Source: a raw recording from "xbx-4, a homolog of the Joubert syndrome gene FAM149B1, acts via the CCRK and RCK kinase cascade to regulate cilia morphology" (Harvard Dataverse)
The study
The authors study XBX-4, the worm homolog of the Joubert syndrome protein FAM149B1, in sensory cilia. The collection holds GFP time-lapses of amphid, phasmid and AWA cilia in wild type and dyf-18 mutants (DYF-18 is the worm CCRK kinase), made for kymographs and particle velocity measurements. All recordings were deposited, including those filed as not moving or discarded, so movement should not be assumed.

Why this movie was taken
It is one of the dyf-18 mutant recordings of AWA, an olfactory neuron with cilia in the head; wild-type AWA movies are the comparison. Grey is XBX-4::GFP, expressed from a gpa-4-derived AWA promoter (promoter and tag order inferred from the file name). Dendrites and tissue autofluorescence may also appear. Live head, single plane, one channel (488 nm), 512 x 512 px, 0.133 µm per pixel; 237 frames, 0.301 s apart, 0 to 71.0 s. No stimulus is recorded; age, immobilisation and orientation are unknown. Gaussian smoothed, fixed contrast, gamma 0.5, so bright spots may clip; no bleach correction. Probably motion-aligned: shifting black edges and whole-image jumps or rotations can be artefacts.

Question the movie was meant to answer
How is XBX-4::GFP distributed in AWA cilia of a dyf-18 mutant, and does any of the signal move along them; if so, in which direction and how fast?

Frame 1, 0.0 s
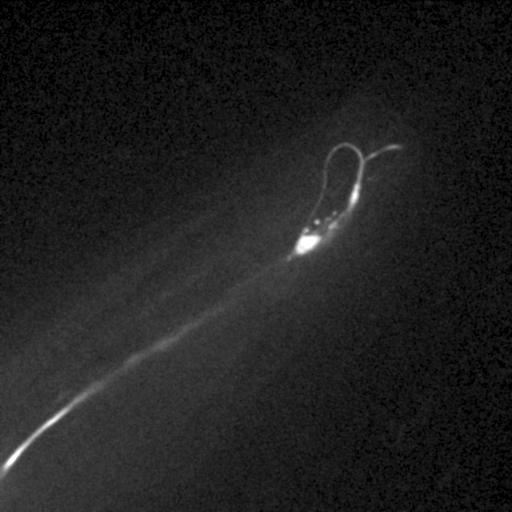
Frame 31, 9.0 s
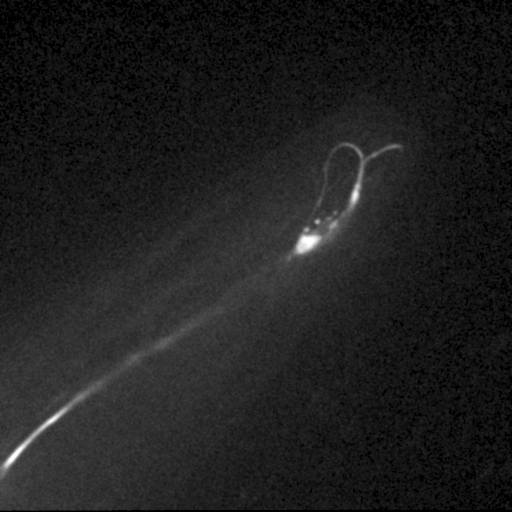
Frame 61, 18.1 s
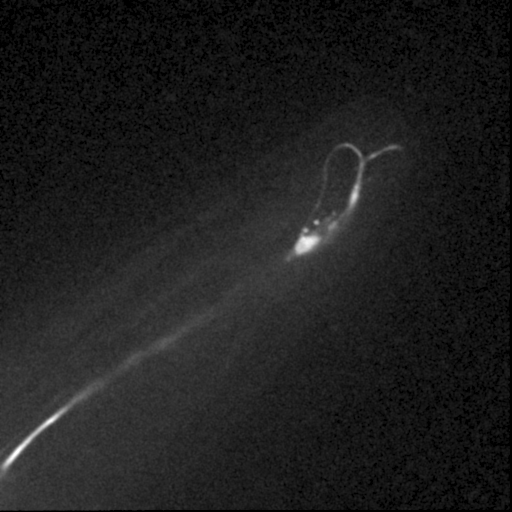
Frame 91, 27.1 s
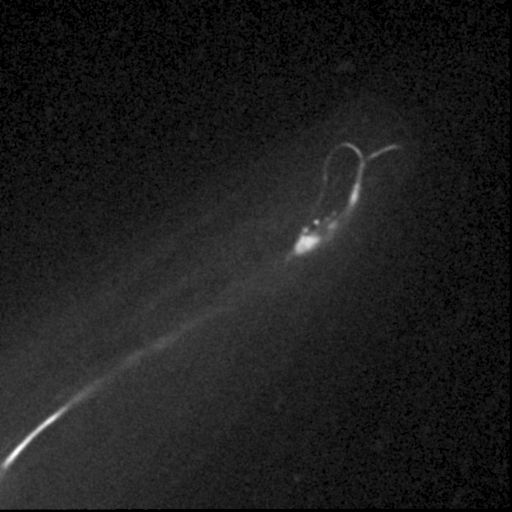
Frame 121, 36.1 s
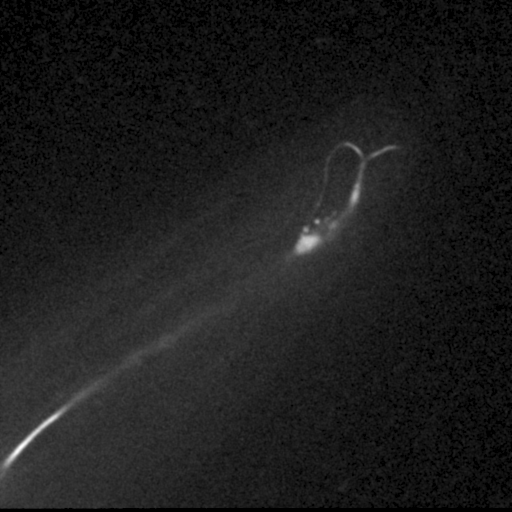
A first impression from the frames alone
Stationary XBX-4 accumulation far from the base, separated by a dimmer stretch. An elongated bright pool keeps its place through all frames, while the process between it and the basal swelling is dimmer and patchy. A gradient from the base would not give a second peak. Inference: it could mark a change in axonemal microtubules, a place where trains stall or reorganise before branching, a tethered XBX-4 complex, or a wider cilium. Its position before the fork suggests a possible link to branch architecture in dyf-18.

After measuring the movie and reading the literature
Fixed protein pool before a cilium's fork
In one mutant worm's smell neuron, a fixed bright pool of the cilium protein XBX-4 sits before the fork, with protein clearly moving outward beyond it; whether the pool marks the cilium's start or a spot farther inside could not be decided.

AWA is an olfactory neuron whose dendrite ends in a cilium that normally branches. In this one dyf-18 cell, XBX-4::GFP fills a large swelling, a dim patchy stretch, then a narrow pool, and beyond it a thin shaft that forks.

The test needed to say what the pool is did not succeed. There is no marker of the ciliary base, membrane or volume, and no z-stack. I therefore looked for movement. Outward-moving signal, around 0.65-0.85 µm/s, is clear in the shaft and branch (scores 0.155 to 0.26), weak at the pool (0.054) and undetected in gap and swelling; 30 windows beside the process never exceeded 0.033. But when artificial trains matched to the shaft were blurred as the gap is, 0 of 8 were detected at widths of 1.2 and 1.4 µm (8 of 8 at 0.9), and the swelling hid even sharp ones (0 of 8). The missing motion there means little.

The pool itself is seen securely. It lies 9.2 µm past the swelling's peak and about 5 µm before the fork and stays put for 71 s (SD 0.13 µm, 237 of 237 frames). Integrated across width it holds about five times the signal of either neighbouring stretch, at least 3.9 times in every frame. Since this was measured frame by frame, time averaging did not make it; clipping is near zero in late frames, where the profile persists. The movie is a single plane, so focus could exaggerate the gap; smoothing of 0.8 px is far too small to create the pool.

What it means is inferred. I favour the start of the cilium (45%), since standing pools with departing trains are known at the ciliary base of other worm neurons (PMC11043347), and wild-type 050 also shows outward motion from its bright pre-fork segment (0.133, off-path maximum 0.024). Against this, 7-9 µm is long for one compartment, and in WT_088 and dyf-18_022 the only suggestive motion scores lay proximal to the bright peaks, though focus jumps affect both. A site deep inside the cilium (25%) and a local thickening (15%) remain possible.

Nothing ties the pool to dyf-18. A loosely similar pattern occurs in 2 of 2 wild-type and 1 of 3 other mutant movies, never at the same distances. With one animal showing this exact arrangement, no claim about the genotype is made.

The source paper could not be opened; the record mentions no pool. The observation is sound; its cause is untested and probably ordinary.

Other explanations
1. Pool inside the cilium, swelling being the true base (stalling, microtubule change or tethered complex; the first reader's reading): 25%. For: distance, narrow shape; gap transport not excluded. Against: pre-fork enrichment also in 2 of 2 wild-type movies, loosely; motion is present at and beyond the pool. No exchange measurement exists.
2. Local thickening with unchanged concentration: 15%. For: slightly wider than the shaft, and blur hides true width. Against: small apparent widening for a fivefold excess. Untested without a volume marker.
3. Focus as the main cause: 10%. For: gap FWHM 0.9-1.4 µm. Against: width-integrated excess about 5x; the sharper distal shaft is equally dim. Out-of-focus light lost by optical sectioning would not be recovered by integration, so not excluded without a z-stack.
4. Swelling and pool in different neurons or dendritic branches: 5%. The gap is poorly resolved.
5. Registration, saturation, smoothing or display artefact: under 1%.

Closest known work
Nearest opened: PMC11043347 (passages): pools of IFT trains, motors and cargo at the ciliary base, from which trains depart in C. elegans phasmid cilia. Same: a standing pool with outward movement beyond it. Differs: phasmid neurons and IFT proteins; here the base is not identified. Left as new: only one XBX-4 pool in one dyf-18 AWA process.
PMC11593760 (passages): AWA stalk rising from a periciliary compartment that can bear ectopic branches when IFT is lost. Not XBX-4 or dyf-18.
PMC9391949 (opened): loss of dyf-18 elongates cilia; AWA lacks clear middle and distal segments, which weakens a segment-boundary reading.
PMC13126320 (passages): xbx-4 behaviour; no pool in the passages read.
PMC4699358 (abstract opening only): KIAA0556, another Joubert protein, is a basal body component.
PMC8692433 and PMC6482063 unavailable.

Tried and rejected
Rejected as full explanations: drift, clipping, bleaching. Defocus is not fully rejected. Rejected as an argument: 'no motion in the gap, hence not cilium', after blur-matched injections failed there; my earlier injections used sharper or brighter trains and overstated sensitivity. The block-reversal null is conservative, so off-process lines were used. Motion in WT_088 (scores -0.022 to 0.054), dyf-18_022 (-0.011 to 0.113) and dyf-18_032 (-0.116 to 0.075, z to -3.1) is affected by focus or registration jumps; dyf-18_003 shows directional streaks along a thin process not identifiable as the same compartment. Width fits in WT_050 failed. Searches found no report of this pool.

